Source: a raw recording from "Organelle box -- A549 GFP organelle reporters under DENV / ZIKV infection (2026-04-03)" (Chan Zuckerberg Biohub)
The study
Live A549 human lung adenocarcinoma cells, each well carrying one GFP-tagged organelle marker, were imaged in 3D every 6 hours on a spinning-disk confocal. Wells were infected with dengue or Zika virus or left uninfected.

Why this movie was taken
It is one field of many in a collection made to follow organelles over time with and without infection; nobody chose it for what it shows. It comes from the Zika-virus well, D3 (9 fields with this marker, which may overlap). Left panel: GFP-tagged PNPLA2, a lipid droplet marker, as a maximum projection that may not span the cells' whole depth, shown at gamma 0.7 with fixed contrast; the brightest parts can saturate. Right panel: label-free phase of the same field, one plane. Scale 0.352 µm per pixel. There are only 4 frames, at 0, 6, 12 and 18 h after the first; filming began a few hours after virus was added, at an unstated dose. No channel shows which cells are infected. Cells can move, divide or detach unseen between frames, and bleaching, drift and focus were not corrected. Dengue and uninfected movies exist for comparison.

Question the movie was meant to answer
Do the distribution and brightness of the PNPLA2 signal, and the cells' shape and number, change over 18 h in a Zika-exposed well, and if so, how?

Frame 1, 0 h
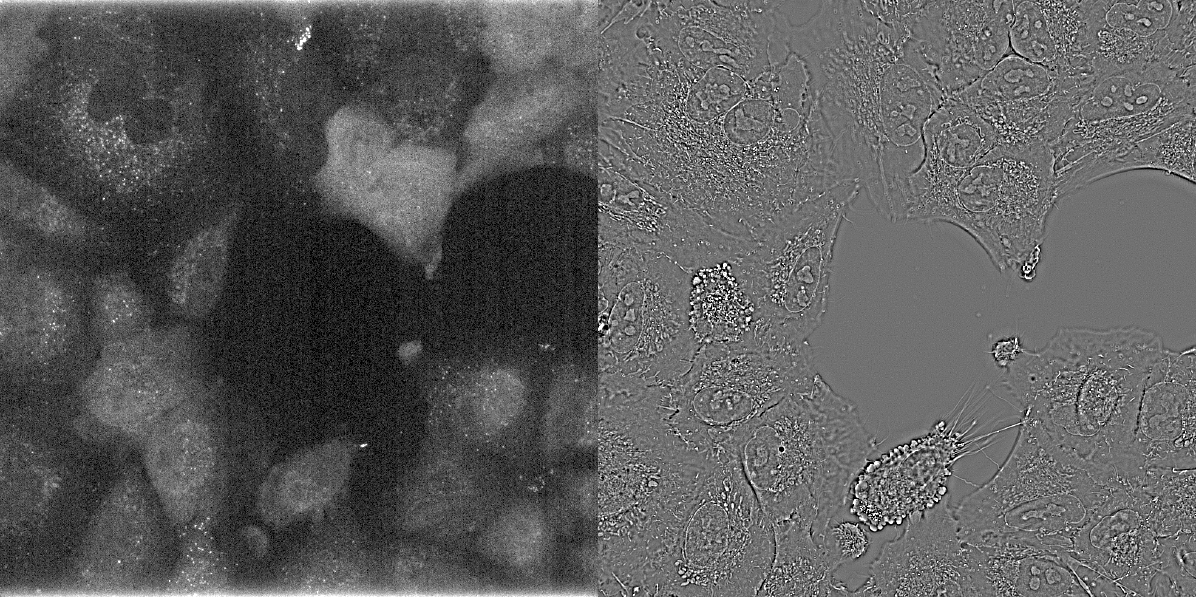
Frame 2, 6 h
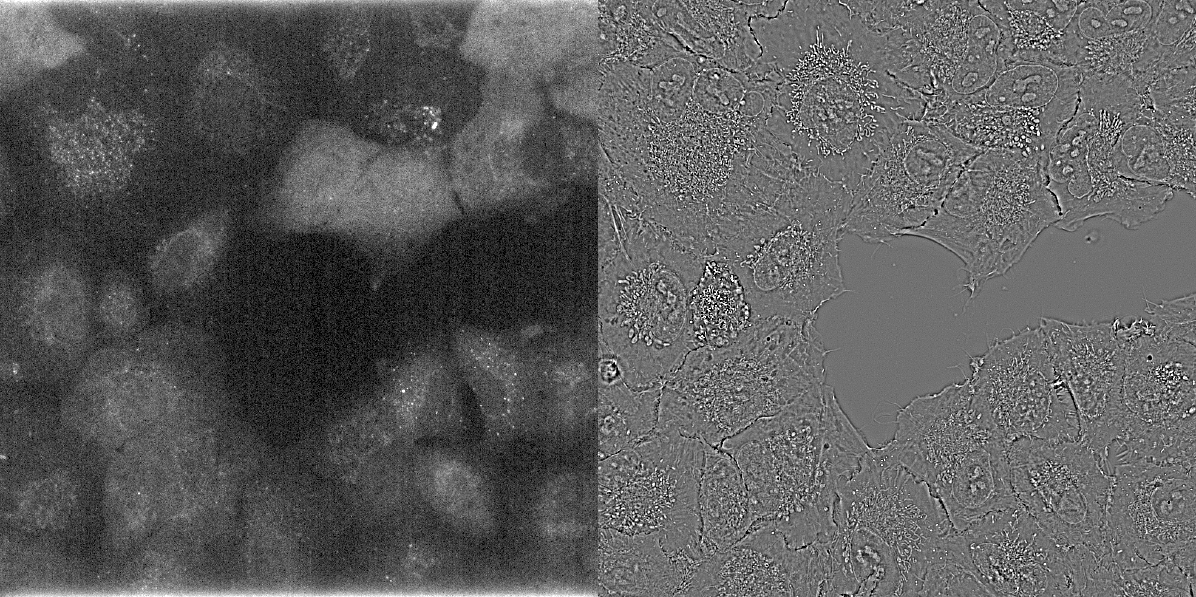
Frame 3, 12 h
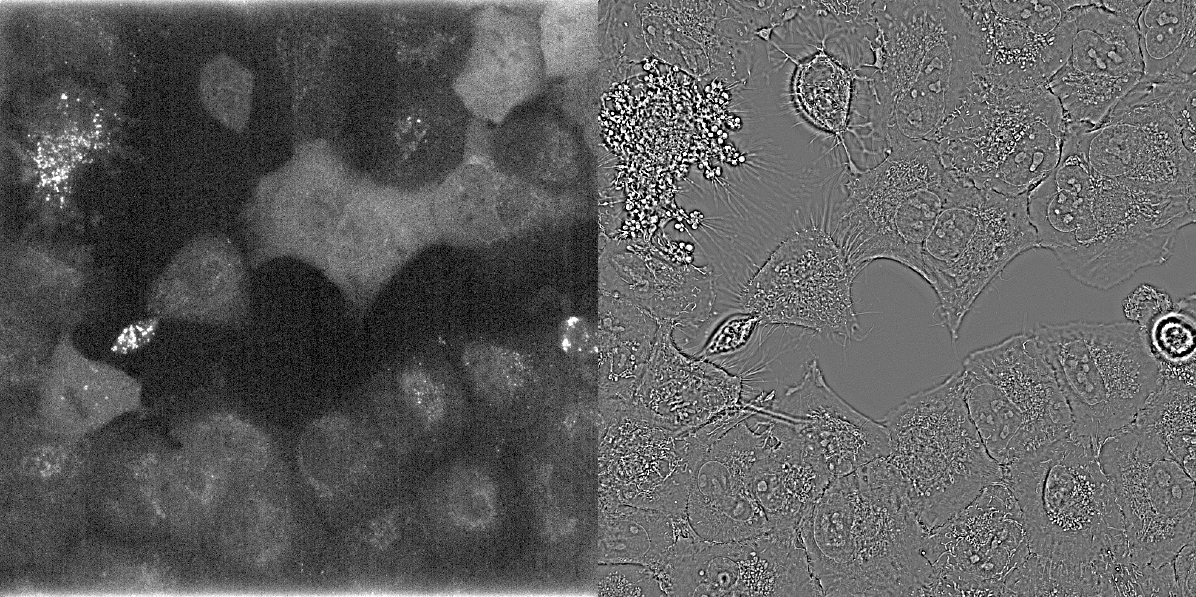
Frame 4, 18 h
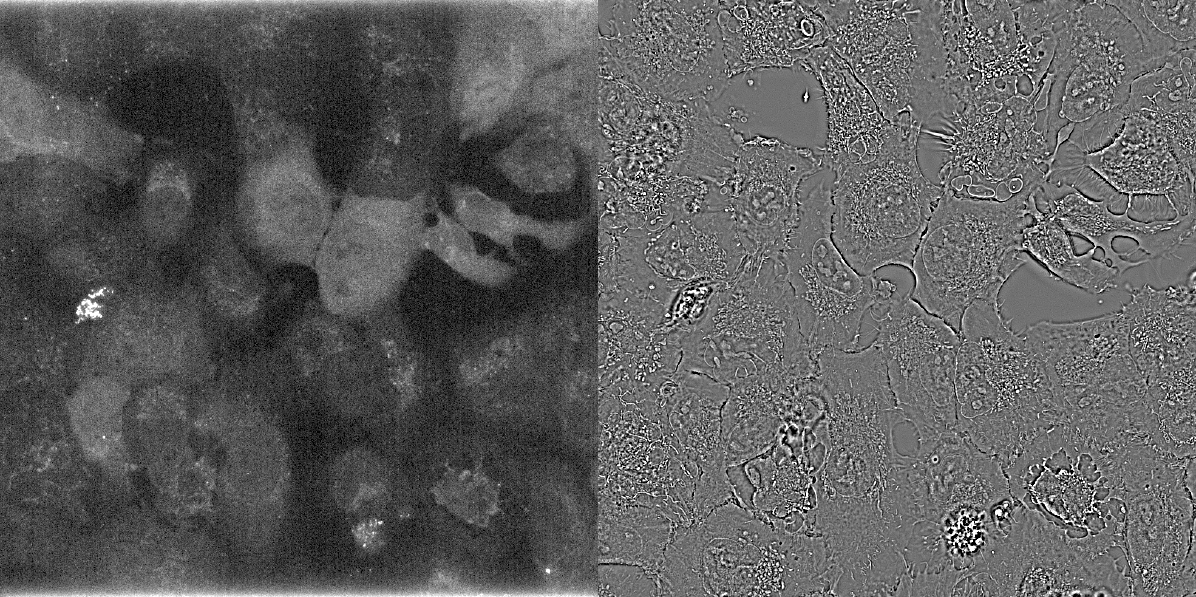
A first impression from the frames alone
Very bright PNPLA2 puncta first appear between 6 and 12 h in three separate contracted cells, while other contracted cells lack them. Frames: none of these sites is strikingly bright at 6 h, yet at 12 h three separated compact cells carry saturating puncta. A contracted teardrop cell at 12 h and the lobed cells at 18 h stay diffuse, and blebbed cells at 0 h were only weakly punctate. Knowledge: PNPLA2 reaches droplets from cytosol and ER and is regulated by CGI-58, G0S2 and phosphorylation; stressed cells often accumulate droplets. Inference: some compact cells may enter a distinct lipid state in which lipase is recruited or droplets build up, and contraction alone does not cause it. A late stage of infection is one candidate, but death-related autofluorescence or protein aggregation could look the same.

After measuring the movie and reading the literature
Some collapsing cells show bright droplet-enzyme spots
In a Zika-exposed well, three of four shrunken or rounded cells carried very bright spots of a tagged lipid-droplet enzyme at 12 h, but an equally spotty contracted cell was seen in an uninfected well, and nothing here shows whether the spots are lipid, clumped protein or glow from dying cells.

What cannot be tested comes first: the movie has no lipid dye, viability dye, infection marker, untagged cells or z-stack, so the material in the puncta, its cause and any virus link stay open.

PNPLA2 (ATGL) is a lipase; tagged ATGL is mostly cytoplasmic and colocalises with droplets (PMC7316345), so diffuse and punctate cells are both expected. At 12 h, 3 of 4 contracted cells in this field carry saturating puncta: the upper-left mass, the spindle and the right-margin round cell; the teardrop is diffuse. A strict detector finds these three clusters and none at 6 h, with a stable field median. Contraction alone is therefore not enough. In field 8 of the same well it is 1 of 4 at 12 h, making 4 of 8.

'First appear' is too strong. A saturating cluster is present at 0 h elsewhere, the upper-left cell already had weaker puncta, and the right-margin cell has no visible past. The 18 h lower blebbed cell is only moderate.

I first favoured simple packing of existing puncta. Equal-sized boxes went against it: puncta excess over local background rose from 93 to 250 at the upper-left site and from 4.5 to 145 for the spindle and its inferred precursor, and total signal rose as well. Packing may add to the look but does not account for it. The maximum projection may not span the cells, so retraction or rounding could bring more material into the slab; this could have made part of the effect.

A Zika-specific reading is weak. Dengue and uninfected fields have no bright contracted cell at 12-18 h, but no strongly contracted cell either. At 0 h one uninfected contracted cell has puncta excess 134, like the spindle, though it is flat and may simply express more GFP.

The best-supported reading is a generic change in some dying or retracting cells, concentrating the marker or adding glow in its channel; recruitment to droplets, aggregation and autofluorescence are not separated.

The record reports nothing on this and no paper was found. The nearest paper opened, PMC4722626, links droplets to apoptosis in renal cancer cells. Zika effects on droplets go both ways: up with less ATGL in neural cells (PMC9992922), down in Huh-7 (PMC7381349). What is left as new is a handful of contracted A549 cells with bright GFP-PNPLA2 puncta, untested for lipid. The useful next step is to score all 35 fields with untagged cells and a lipid dye.

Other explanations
These overlap with the best class and say what the material is or what drives it.
1. Lipase recruitment or droplet growth (about 0.25). For: punctate excess rises; ZIKV 8 at 18 h has a GFP-rich cell with a diffuse pool plus bright puncta; droplet formation accompanies apoptosis elsewhere (PMC4722626). Against: no dye; puncta uncorrelated with phase beads (r = 0.07, 0.09, -0.10; single plane vs projection, weak).
2. Autofluorescence, aggregates or lysosomal protein in dying cells (about 0.25). For: total box signal rises too, 1845 to 2291 and 338 to 439, as added glow would; bright debris in an uninfected field. Against: other collapsed or blebbed cells stay dim. No untagged cells.
3. Packing of pre-existing puncta alone (about 0.15). For: UL cell was already punctate. Against: excess not conserved; thickening and focus could still explain part.
4. Zika-specific late state (about 0.1). For: only ZIKV fields at 12-18 h. Against: one well, possibly overlapping fields, untested controls, uninfected contracted cell equally punctate.
5. Display, edge or noise artefact (under 0.05). Against: fixed contrast, stable median, clusters confined to cells.
6. Projection/focus: the maximum projection may not span the cells. A rounded or retracted cell can bring more material into the imaged slab, or overlap puncta, and so look brighter with no molecular change. It could have produced part of the contrast, and the dim cells may be partly out of the slab. Not excluded; cannot be tested without the z-stack.

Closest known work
Nearest opened: PMC4722626 (abstract and background passages): MIR494 in renal cancer cells lowers survival with more lipid droplets, and states that apoptosis is associated with droplet formation. Same: droplets with cell death. Differs: dye and EM, no virus, no PNPLA2. Left as new: only a few GFP-PNPLA2-bright contracted A549 cells, lipid content untested.
PMC9992922 (opened): ZIKV raises droplets and lowers ATGL protein in SH-SY5Y and neural stem cells at 48 h; lower ATGL would not by itself predict brighter PNPLA2.
PMC7381349 (opened): ZIKV lowers droplet number and volume in Huh-7 at 24 h; opposite direction.
PMC7316345 (opened): tagged ATGL is mostly cytoplasmic and colocalises with droplets; HCV context.
PMC9604050 (opened): review of droplets in ZIKV; no dying-cell puncta in passages read.
PMC8122965 (not opened, abstract): droplet motility in ZIKV-infected astrocytes.
None read shows bright GFP-PNPLA2 puncta in collapsing A549 cells.

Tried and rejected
Measurements against my reading: the first version favoured packing alone, from unequal boxes with no rise; equal boxes show puncta excess rising 93 to 250 and 4.5 to 145, and total rising, so I dropped packing as the main explanation. The thresholded puncta sum of a check (UL 53, 21, 615; spindle site 14, 0, 227) also went against packing. In ZIKV 8 the box total fell from 1373 at 6 h to 748 at 12 h while excess rose 32 to 141, but the boxes are not certainly the same cell.
A looser detector flagged ordinary perinuclear puncta; the strict one still flags bright diffuse cells in ZIKV 8 and uninfected1_5, set aside by eye. A check returned nothing and was rerun as a check. Automatic contracted-cell calls: at cut 58 (12-18 h: ZIKV 7 of 47 regions bright, DENV 0 of 11, uninfected 0 of 17; at 0 h uninfected 3 of 7) they include flat textured cytoplasm and are not cell counts; at cut 72 only ZIKV fields have regions (ZIKV 4: 3 of 4 then 1 of 2; ZIKV 8: 1 of 3 then 0 of 4). Not tested statistically. A folder 'other2' was visible in the sandbox but was not one of my five openings and was not used.

